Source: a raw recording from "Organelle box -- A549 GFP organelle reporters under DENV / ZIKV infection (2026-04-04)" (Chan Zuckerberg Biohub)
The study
Live A549 human lung adenocarcinoma cells, each well carrying one GFP-tagged organelle marker, were imaged in 3D every 6 h on a spinning-disk confocal, either uninfected or infected with Dengue or Zika virus. The GOLGA2 line has two wells per condition and 18 fields per condition; fields of one well may overlap and are not independent replicates.

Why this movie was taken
It is one uninfected control field (well B1), for comparison with infected fields sharing its layout and fixed contrast. It was not chosen for any event. Left panel: GFP-tagged GOLGA2, a Golgi marker, as a maximum projection that may not span the cells' full depth (gamma 0.7, reduced in size; the brightest parts can saturate). Right panel: label-free phase of the same field, one plane. Scale 0.352 µm per pixel. There are only 5 frames, at 0, 6, 12, 18 and 24 h after the first frame; filming began a few hours after virus was added to the infected wells. Cells can move, divide or detach unseen between frames. Bleaching, drift and focus are uncorrected. No nuclear, membrane or infection channel is shown.

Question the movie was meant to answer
Without virus, what do the GOLGA2 signal and the cells look like over 24 h, and what, if anything, changes between frames?

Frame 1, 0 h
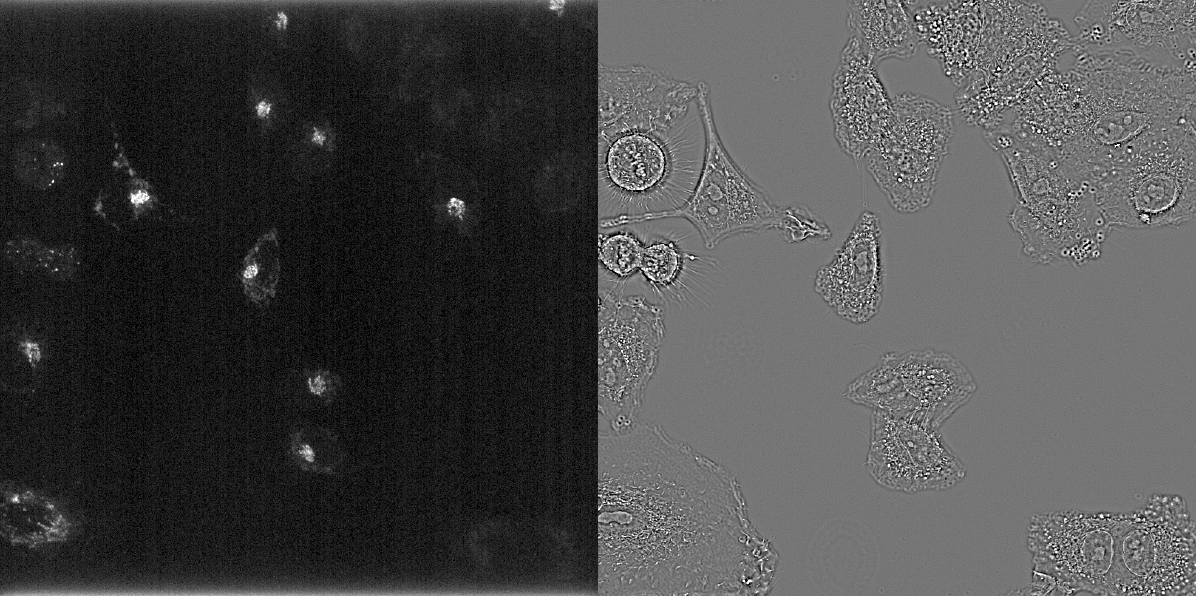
GOLGA2 (GM130) is a matrix protein on the cis face of the Golgi, where cargo arrives from the ER; it helps tether incoming vesicles and link stacks into a ribbon. In other cultured cells, dynein gathers that ribbon near the centrosome during interphase, and mitotic kinases drive its dispersal so that both daughters inherit Golgi. Dengue and Zika virions mature through this pathway, so this uninfected field shows how much the Golgi varies without virus.

The A549 cells are subconfluent, some in spread islands and others isolated. Most labelled interphase cells hold GOLGA2 in one compact cluster, probably juxtanuclear, though no nuclear marker confirms it. The large spread cell at the lower left carries a more extended, strand-like Golgi, and a cell with several long processes has extra puncta along one of them. One isolated cell adds a faint cytoplasmic meshwork, perhaps GOLGA2 outside the Golgi or overexpressed tag.

At the left, a rounded cell ringed by retraction fibres and an adjoining round pair have only scattered puncta. This fits mitosis and late division, so dispersed GOLGA2 here need not mean damage. Much of the upper-right island and the cell or pair at the lower right show little signal, suggesting uneven expression or Golgi outside the projected depth. That island already carries small droplet-like bodies and some densely granular cells, so these are part of the uninfected starting state.

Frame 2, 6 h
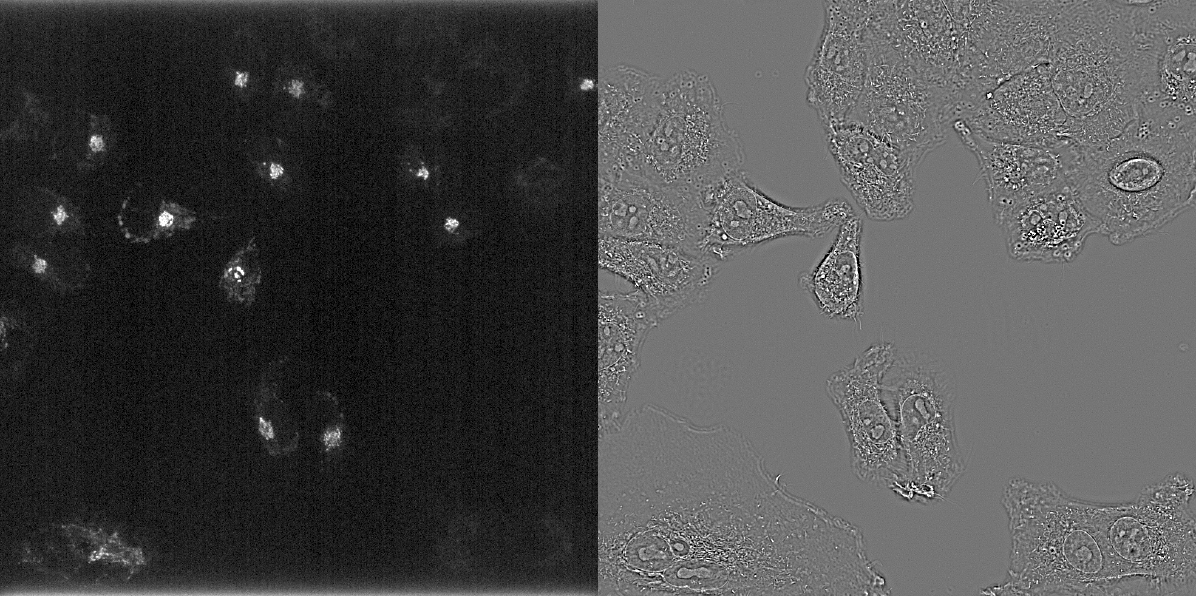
The dividing cells at the left have apparently left mitosis and rebuilt their Golgi. The rounded cell and round pair are gone; spread cells occupy that area, with three compact GOLGA2 clusters where there had been scattered puncta. In other mammalian cells, mitotic kinase activity falls at exit, vesicles fuse into stacks, and dynein gathers them, usually within a few hours. The 6 h gap hides the sequence and exact lineage, but this supports the reading that the dispersal was mitotic and reversible.

The cell with long processes has drawn most of them in. Its cluster persists, while puncta now curve around a dark, nucleus-sized area that matches its phase nucleus, strengthening the juxtanuclear reading. The giant cell now shows two large nuclei and a small one beside them in phase, with its strand-like Golgi spread around them, so it is probably multinucleate.

The isolated cell is narrower, and its cluster has resolved into a few bright fragments. This could reflect early mitotic unlinking, stress or overexpressed tag; without virus, it shows that fragmentation alone is not an infection signature. The lower pair has rearranged side by side, each keeping a compact Golgi.

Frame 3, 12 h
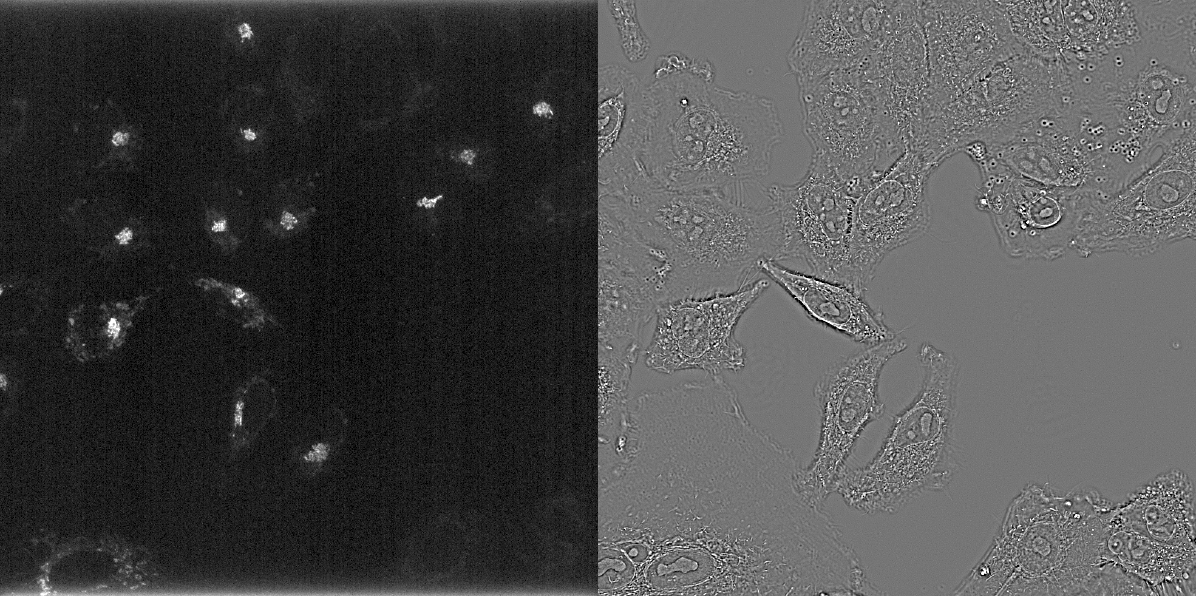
Between 6 and 12 h the labelled cells remodel their shape and neighbour contacts while most keep a compact Golgi, as expected of motile interphase cells. The isolated cell has drawn out into a spindle but still appears as one cell, with a small fragmented GOLGA2 cluster and a cytoplasmic meshwork. That weakens the early-mitosis reading of its 6 h fragments; shape change, stress or tag overexpression remain possible. The cell that earlier had long processes has probably become the broader cell beside it, since its bright cluster and perinuclear arc of puncta persist.

The lower pair has pulled apart and elongated. One cell's Golgi now forms a bar about 9 µm long along its nucleus, perhaps a ribbon stretched or turned with the cell, and a right-hand island cell also has an elongated Golgi. In the giant cell GOLGA2 curves around a dark area that matches one of its large nuclei in phase.

Two labelled cells now occupy the central island's lower edge where one cluster lay before; division and migration both fit. Droplet-like bodies in the right-hand island, present since the start, are now scattered widely over its cells, possibly vacuoles or blebs, without virus.

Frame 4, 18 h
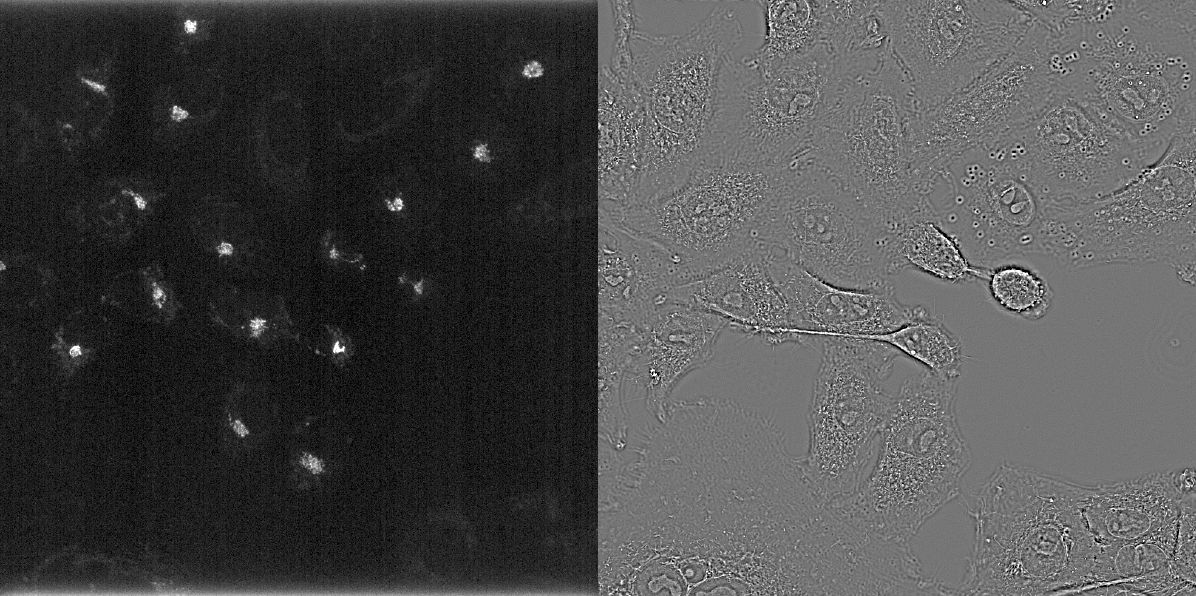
One cell at the central island's lower edge has probably divided: two compact, thick cells now lie there, joined by a thin bridge. Each already holds a small GOLGA2 cluster, with about half the signal of the edge cells at 12 h, as expected if one Golgi were shared. In both, puncta trail toward the bridge. In other mammalian cells, telophase Golgi re-forms as a larger ribbon by the centrosome and a smaller one near the midbody, which later merge (PMC4679863), so this may be a reassembly stage that the 6 h frame missed. Two motile cells pulling apart could look similar.

A neighbouring cell trails a long process past others, probably a slowly retracting tail, with its Golgi compact in the cell body. It is one of four labelled cells where two lay at 12 h; division or arrival from the left edge both fit, so its descent from the spindle cell is uncertain. The lower pair has regained contact, and the bar-shaped Golgi is a more compact cluster again, so that elongation was reversible. A cell in the upper-left group now has a similar flat, bar-like Golgi, so this shape recurs in interphase-looking cells.

The giant cell's Golgi is now largely cut off by the field edge, so its dimming is not evidence of loss. Droplet-like bodies persist in the right-hand island, where labelled Golgi remain compact.

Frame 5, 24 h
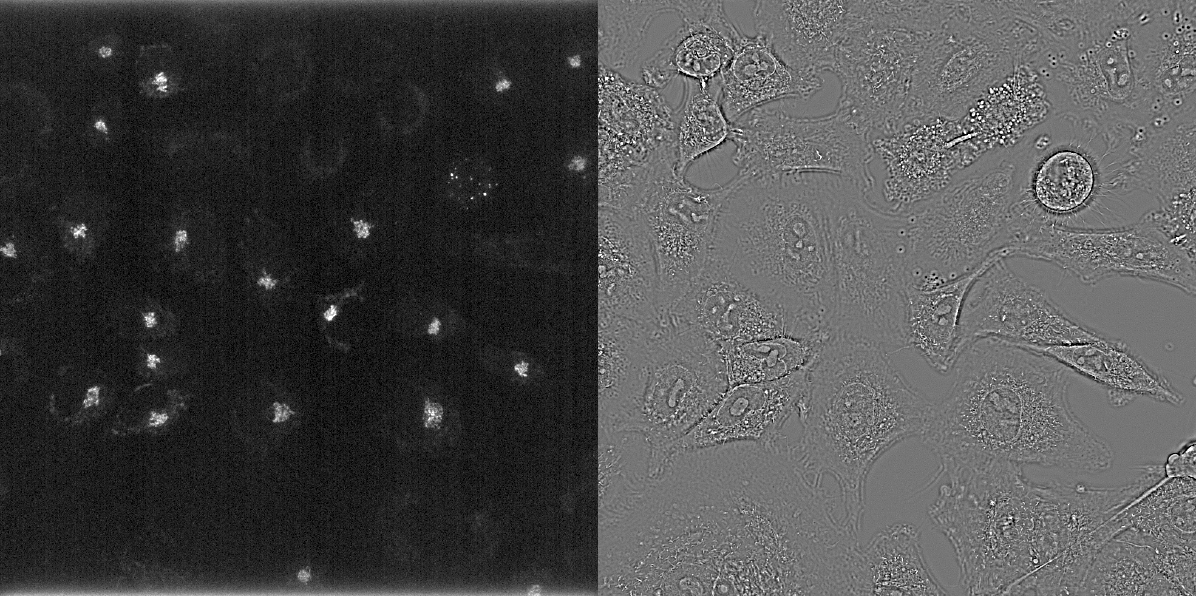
A right-hand island cell has probably entered mitosis, repeating the 0 h pattern in a different place. It is round and ringed by retraction fibres, and its GOLGA2 is split into scattered puncta where a compact cluster lay nearby at 18 h. Without a chromatin marker, the exact stage is uncertain.

In the upper-left group another cell has probably just divided. A rounded cell and the narrow cell beside it are joined by a short, thick bridge, and each holds one small compact cluster of nearly equal size. Their Golgi look more fully gathered than in the 18 h pair, with few trailing puncta, so these daughters may be later in reassembly while still attached; close contact between unrelated cells is less likely but not excluded. Rounding alone therefore does not mean a dispersed Golgi.

The 18 h bridged pair is gone; spread cells with single compact clusters occupy the space, which supports the division reading, though lineage is uncertain. The long tail has gone too, probably retracted.

Two neighbouring cells in the central island are now densely granular, as some cells were at 0 h. Their faint perinuclear signal resembles that of cells in the same area at 12 and 18 h, so granularity probably arose in low-signal cells without loss of a bright Golgi. Across 24 h, GOLGA2 stays mostly compact, with dispersal mainly in mitotic-looking cells.

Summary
GOLGA2 marks the cis-Golgi, where ER cargo enters. In other mammalian cells, it helps hold stacks in a ribbon that dynein gathers near the centrosome, and mitotic kinases disperse that ribbon for inheritance. This field fits that cycle, although each transition falls between frames.

At 0 h most labelled cells hold one compact cluster, while a rounded cell and a round pair at the left have scattered puncta. By 6 h spread cells with compact clusters occupy that area, so the Golgi has apparently reassembled. At 12 h motile cells have changed shape and contacts, and one Golgi is bar-shaped; it is more compact again by 18 h. Also at 18 h, a probable late-dividing pair shares a bridge, each cell with a small cluster and puncta trailing toward the bridge. By 24 h that pair has gone, a rounded right-hand island cell has dispersed puncta, and a second bridged pair at the upper left holds two small, nearly equal clusters. Cells meanwhile fill much of the open space, and compact clusters rise from about 10 to 22, through division, migration or drift.

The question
The movie answers this partly. Without virus, GOLGA2 is usually one compact, juxtanuclear cluster at every time point, with no general fragmentation or loss over 24 h. Its clearest dispersal is in mitotic-looking cells (0 and 24 h); compact clusters at 6 h in the area of the earlier ones suggest recovery, and the bridged pairs at 18 and 24 h look like stages of reassembly. A field from another uninfected well also has a rounded, fibre-ringed cell with scattered puncta. Some interphase-looking cells also vary: fragments at 6 h, bars at 12 and 18 h and an extended Golgi in the giant cell. The cells spread, move and probably divide. Six-hour gaps, no nuclear marker and a possibly incomplete projection leave lineage, stage and weak signal unresolved. One field cannot set the control range or show a virus effect.

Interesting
1. The giant, apparently multinucleate cell (two large nuclei and a small one from 6 h) has a strand-like Golgi curving around a nuclear area (0–12 h). Multiple centrosomes or extreme spreading might distribute its Golgi. Confidence is high that it is extended, low on cause. Stain pericentrin and DNA, and compare cells by nuclear number and area.

2. From 0 h onward, many cells show little GOLGA2 or a faint perinuclear ring without a bright cluster. These could be low expressers, autofluorescence or Golgi outside the projection. The variation is clear, its cause uncertain. Compare untagged cells, stain endogenous GOLGA2 and project the full depth.

3. Droplet-like bodies and some densely granular cells are present from 0 h; the droplets persist in the right-hand island, and two neighbouring central-island cells are densely granular at 24 h. Droplet-laden cells also occur in another uninfected well. Vacuoles, lipid, surfactant-like lamellar bodies or imaging stress are possible; A549 cells can form lipid droplets and, after weeks, lamellar bodies (PMC5085087). Confidence is high that they occur without virus, low on identity. Use LipidTOX and LysoTracker or LAMP1, with unilluminated controls.

